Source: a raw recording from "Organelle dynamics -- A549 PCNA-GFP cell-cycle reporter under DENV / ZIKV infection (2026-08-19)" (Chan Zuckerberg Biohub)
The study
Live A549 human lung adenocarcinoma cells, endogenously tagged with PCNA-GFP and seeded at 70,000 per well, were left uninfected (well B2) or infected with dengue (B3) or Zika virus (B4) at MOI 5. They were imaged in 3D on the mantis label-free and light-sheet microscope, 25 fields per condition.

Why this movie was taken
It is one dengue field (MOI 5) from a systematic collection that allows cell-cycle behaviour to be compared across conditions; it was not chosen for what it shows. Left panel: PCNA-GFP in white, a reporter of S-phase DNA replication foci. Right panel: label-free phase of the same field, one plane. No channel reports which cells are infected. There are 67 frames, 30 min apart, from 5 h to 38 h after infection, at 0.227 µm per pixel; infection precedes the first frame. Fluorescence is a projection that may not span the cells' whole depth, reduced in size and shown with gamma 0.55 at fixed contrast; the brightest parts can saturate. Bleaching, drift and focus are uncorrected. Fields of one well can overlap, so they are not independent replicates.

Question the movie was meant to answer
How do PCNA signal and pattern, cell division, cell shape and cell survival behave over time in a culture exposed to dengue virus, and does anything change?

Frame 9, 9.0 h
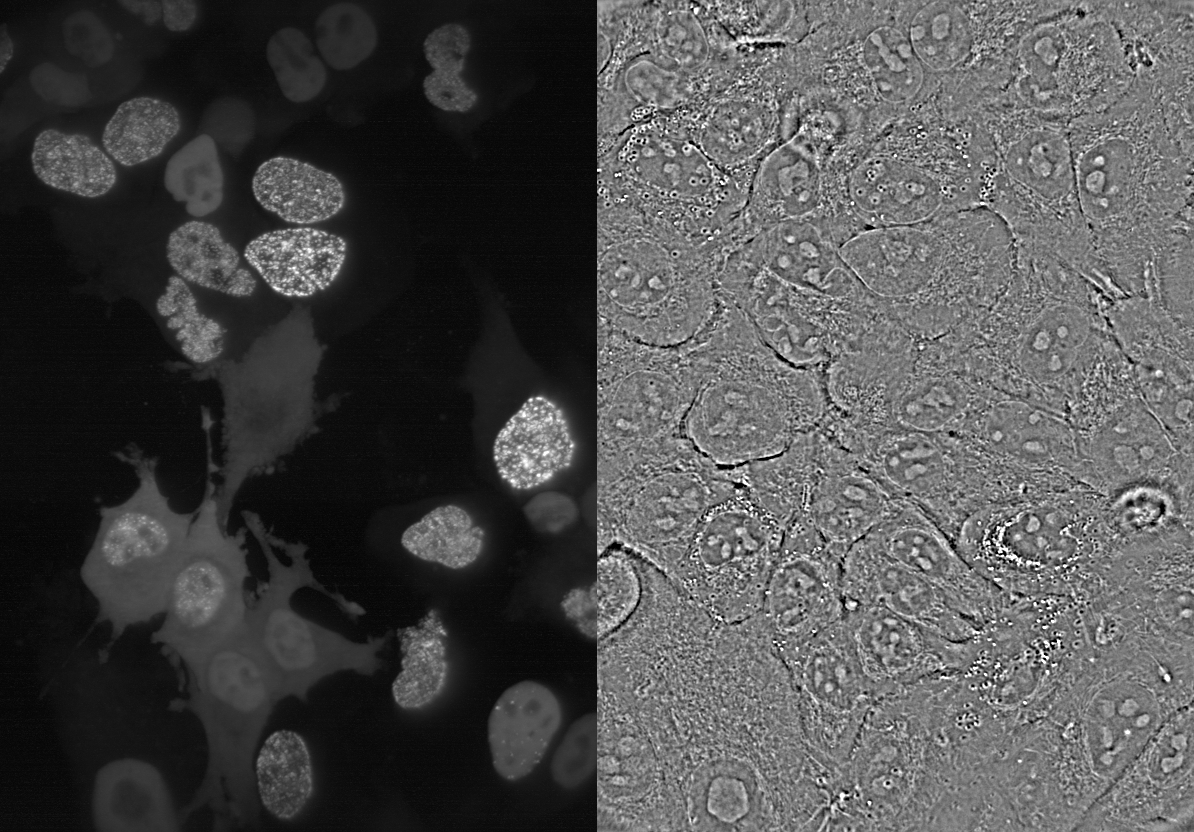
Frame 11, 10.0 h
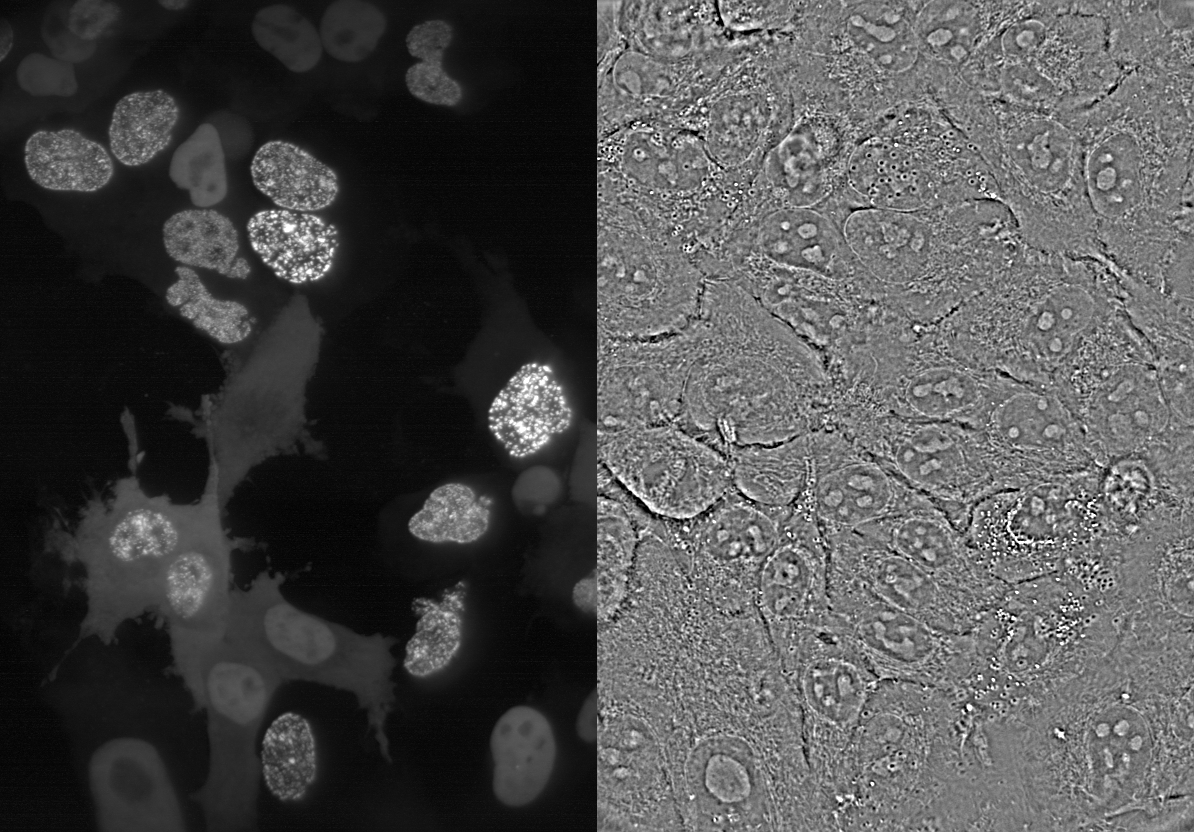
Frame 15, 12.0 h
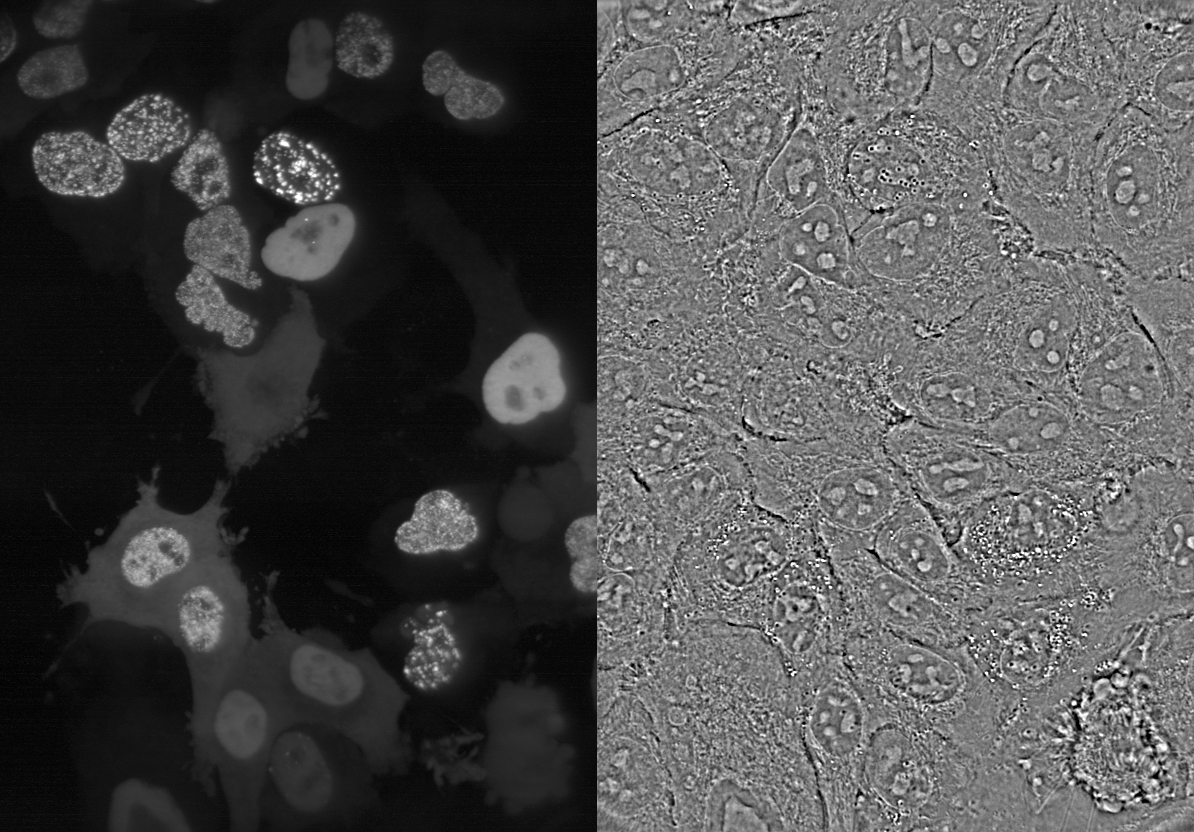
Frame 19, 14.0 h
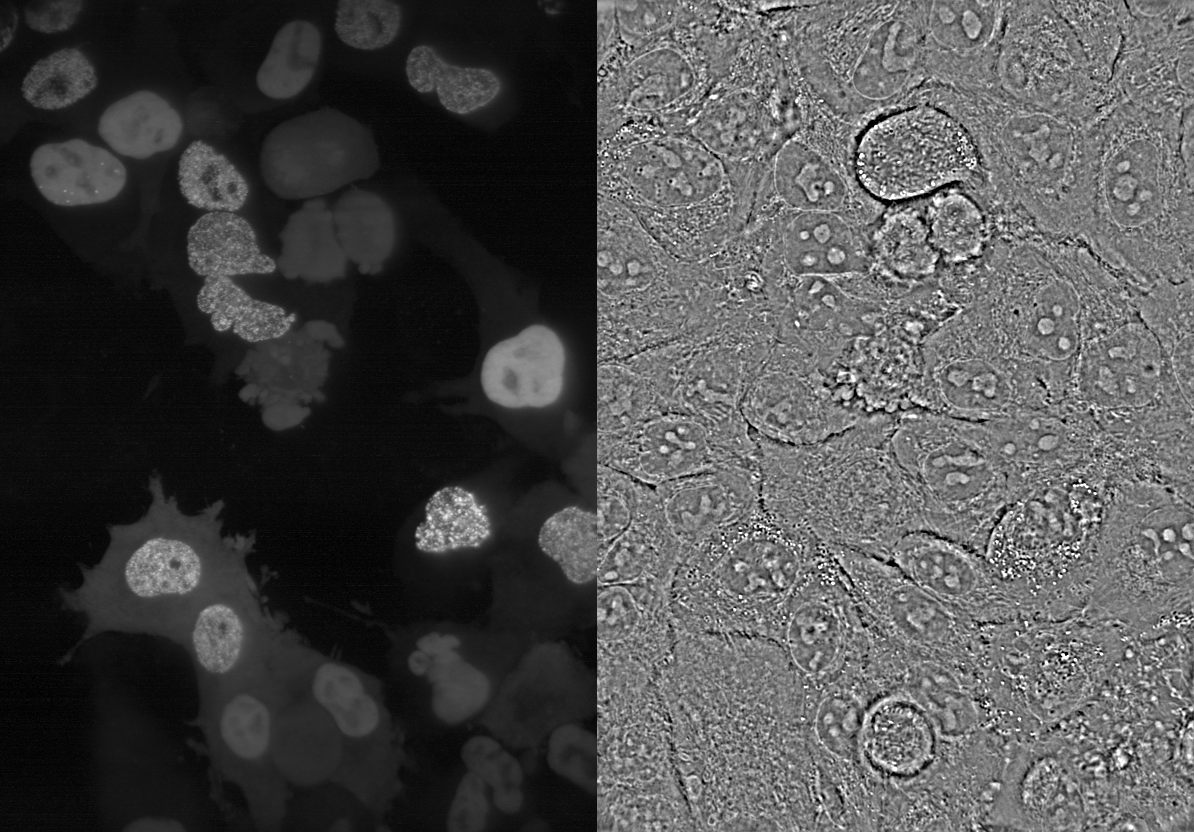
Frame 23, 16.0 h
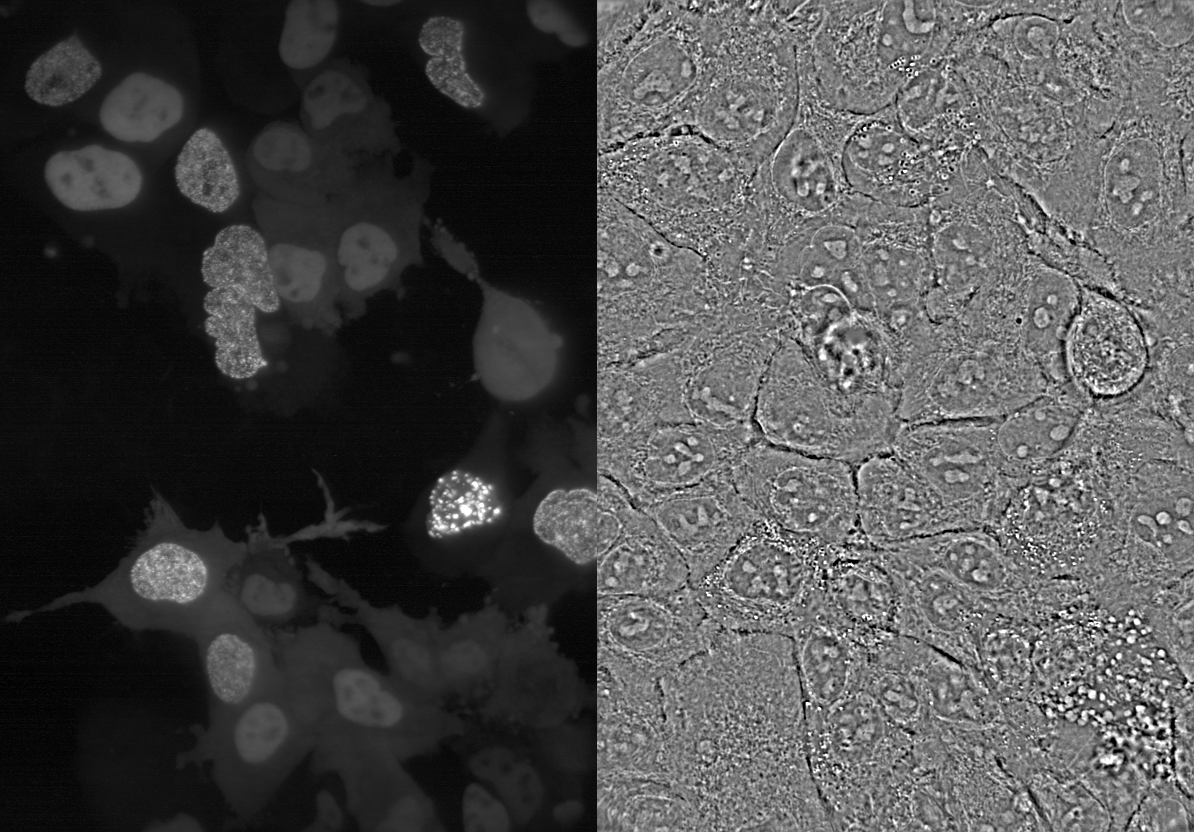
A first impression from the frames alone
Fate after S phase switches: labelled cells finishing replication before about 13.5 h divide, while later finishers die, stall or show no resolved daughters. Seen: most followed nuclei that lose foci between about 9 and 13.5 h round up 1-4 h later, and most give daughters with re-formed nuclei (the first leaves two side-by-side nuclei and an apparently anucleate fragment). Of those losing foci from about 17 h, the indented nucleus dies near 21 h and the lobed pair collapses at 20 h. The right-edge cell (smooth 21.5 h) rounds at 23.5 h without resolved daughters, and the lower-left pair stays smooth for 6-7 h. Inference: aligning each cell to its own S-phase exit partly removes the cohort problem raised in the summary and places the change in G2 or mitotic competence, earlier than the death wave. Infection, accumulated light stress or abnormal ploidy could each cause it. The central nucleus finishes too late (about 36 h) to count.

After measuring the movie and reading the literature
Dengue-exposed cells often skip last visible replication stage
In three filmed fields of one dengue-exposed well, 15 of 22 measured nuclei that stopped showing DNA-copying spots later than 16 hours after infection did so without the bright late stage seen in 15 of 16 uninfected nuclei, and only 3 of 15 followed cells went on to enter division, against 11 of 12 uninfected ones.

What could not be tested comes first. Nothing here shows which cells are infected or how much DNA they copied, each condition is one well, and fates were scored unblinded. Cause and mechanism are therefore inferred.

A cell copying its DNA shows PCNA as fine speckles, then for a few hours as large bright clusters. The clusters vanish quickly, the nucleus turns smooth, and hours later the cell divides. The reader proposed that cells ending this before about 13.5 h divide and later ones do not.

The time-dependence is real in the three dengue fields opened, all from one well. Of scored cells losing foci before 16 h, 17 of 19 entered mitosis; after 16 h, 3 of 15 did, none giving two resolved daughters, while 7 died and 5 showed no mitosis over 5.5-12 h. In three uninfected fields 11 of 12 late cells entered mitosis; the twelfth faded and did not divide while in view. The boundary is nearer 16 h. Uninfected G2 can last 6.5 h, so several non-dividing cells, including the reader's lower-left pair, are weak evidence.

The reader assumed that losing foci means finishing replication. Foci contrast suggests otherwise. A steep rise preceded 26 of 27 uninfected exits and 17 of 20 early dengue exits, but only 7 of 22 late dengue exits; the other 15 dissolved at low contrast, about 0.11-0.31 against 0.34-0.49. The difference is visible by eye. Among scored late dengue cells none of 10 faders entered mitosis, against 3 of 5 that ramped. So much of the change seems to begin in S phase.

Several measurements go against a simple early stop. Two faders kept foci for about 20 h with a modest mid-way rise, so they may have finished slowly. Some faders died soon afterwards, so sickness may come first. Among ramping cells one died, one stalled 12 h and three rounded without resolved daughters, so a defect after S exists too. One early dengue cell waited about 10 h before dividing.

The projection may miss depth and flatten texture. Nuclei in the same late fields ramp normally, one to 0.48 at 26 h, so this is unlikely to explain the pattern, but focus was not measured per cell. Light stress is unlikely given the uninfected fields. Crowding or another well difference remains open.

The record reports no cell-cycle result. The nearest paper opened shows Zika driving unscheduled mitosis in neural progenitors (PMC9093132). What is left as new is the missing late-S pattern in dengue-exposed cells, tied cell by cell to failed division. My searches were few. EdU, DNA content and dengue antigen in replicate, density-matched wells would decide it.

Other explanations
1. G2/mitotic block alone (the reader's reading). For: of 5 scored late ramping dengue cells, 1 died, 1 stalled 12 h and 3 rounded without resolved daughters. Against: 15 of 22 late exits lack the late-S ramp. Sole cause 0.15; second component 0.6.

2. Slow S phase that finishes with weak clustering. For: two nuclei with about 20 h of foci and a mid-way rise. Against: about 7 h foci in others. 0.2 as main account; not separable without EdU.

3. General sickness or dying cells losing PCNA. For: 7 of 12 non-dividers died. Against: several survive 6-12 h. Could be the proximate route, not excluded: 0.25.

4. Well difference or crowding. Dengue fields look denser; one well each. Early dengue cells mostly ramp and divide normally. 0.25.

5. Light stress. Uninfected cells filmed alike ramp (15 of 16) and divide (11 of 12) late. 0.05.

6. Projection, focus, bleaching, saturation. The projection may miss depth and lower texture; background falls. Speckles stay sharp before fading and neighbours in the same fields ramp, but focus was not measured per cell. Half-hour sampling should not miss a climb lasting hours. Saturation lowers peaks of bright ramping nuclei, not faint ones. 0.07.

7. Abnormal nuclei. The lobed pair is abnormal; lobed uninfected nuclei (231,598; 354,494; 433,190) ramp and divide. 0.05.

8. Censoring. Uninfected G2 reaches about 6.5 h, so cells followed 5.5-7.5 h (lower-left pair, 256,134, 382,608) are weak cases; the deaths and the 12 h stall remain.

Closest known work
Nearest opened: PMC9093132 (passages). Zika-infected human neural progenitors accumulate DNA damage, do not activate Chk1/Chk2 and enter unscheduled mitosis. Same: flavivirus, failed division, death. Differs: Zika, neural progenitors, inappropriate mitotic entry; here entry falls.

PMC5180086 (passages opened): live imaging of Zika-infected progenitors with abnormal mitoses and progeny death. Differs: no S-phase reporter.

Left as new: loss of the PCNA late-S pattern in single live dengue-exposed cells, linked to each cell's failure to divide.

Not opened, search openings only: PMC3887112 (parvovirus S/G2 block through cyclin B1 depletion), PMC8874441 (vaccinia cell-cycle shift), PMC3447815 and PMC5464964 (PCNA imaging separates S stages), PMC11765805 (hydroxyurea removes PCNA from stalled forks), PMC7619400 (S phase fails to finish without the replication checkpoint).

No dengue paper on this was found in 8 searches; the searches were few and match only titles and abstracts.

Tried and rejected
Fixed switch at 13.5 h: rejected, exits at 14.5 and 15.5 h still rounded. Pure G2 switch: rejected as sole reading. Light stress: unlikely from uninfected fields.

Corrected on re-checking: the uninfected nucleus (80,310) was left out of the earlier 11 of 11 and 26 of 26; the fading peaks were given as 0.15-0.25 although they run from about 0.11 to 0.31; and the p value from a check no longer matches the counts.

Weak points in the counting: automatic events include duplicates and debris; main (245,700) was tracked with a 15-pixel offset; B_3_0056 (115,365) was scored by eye; main (115,430) was not matched by the tracker. Unscored: main (36,38), B_3_0023 (524,364) and (66,44).

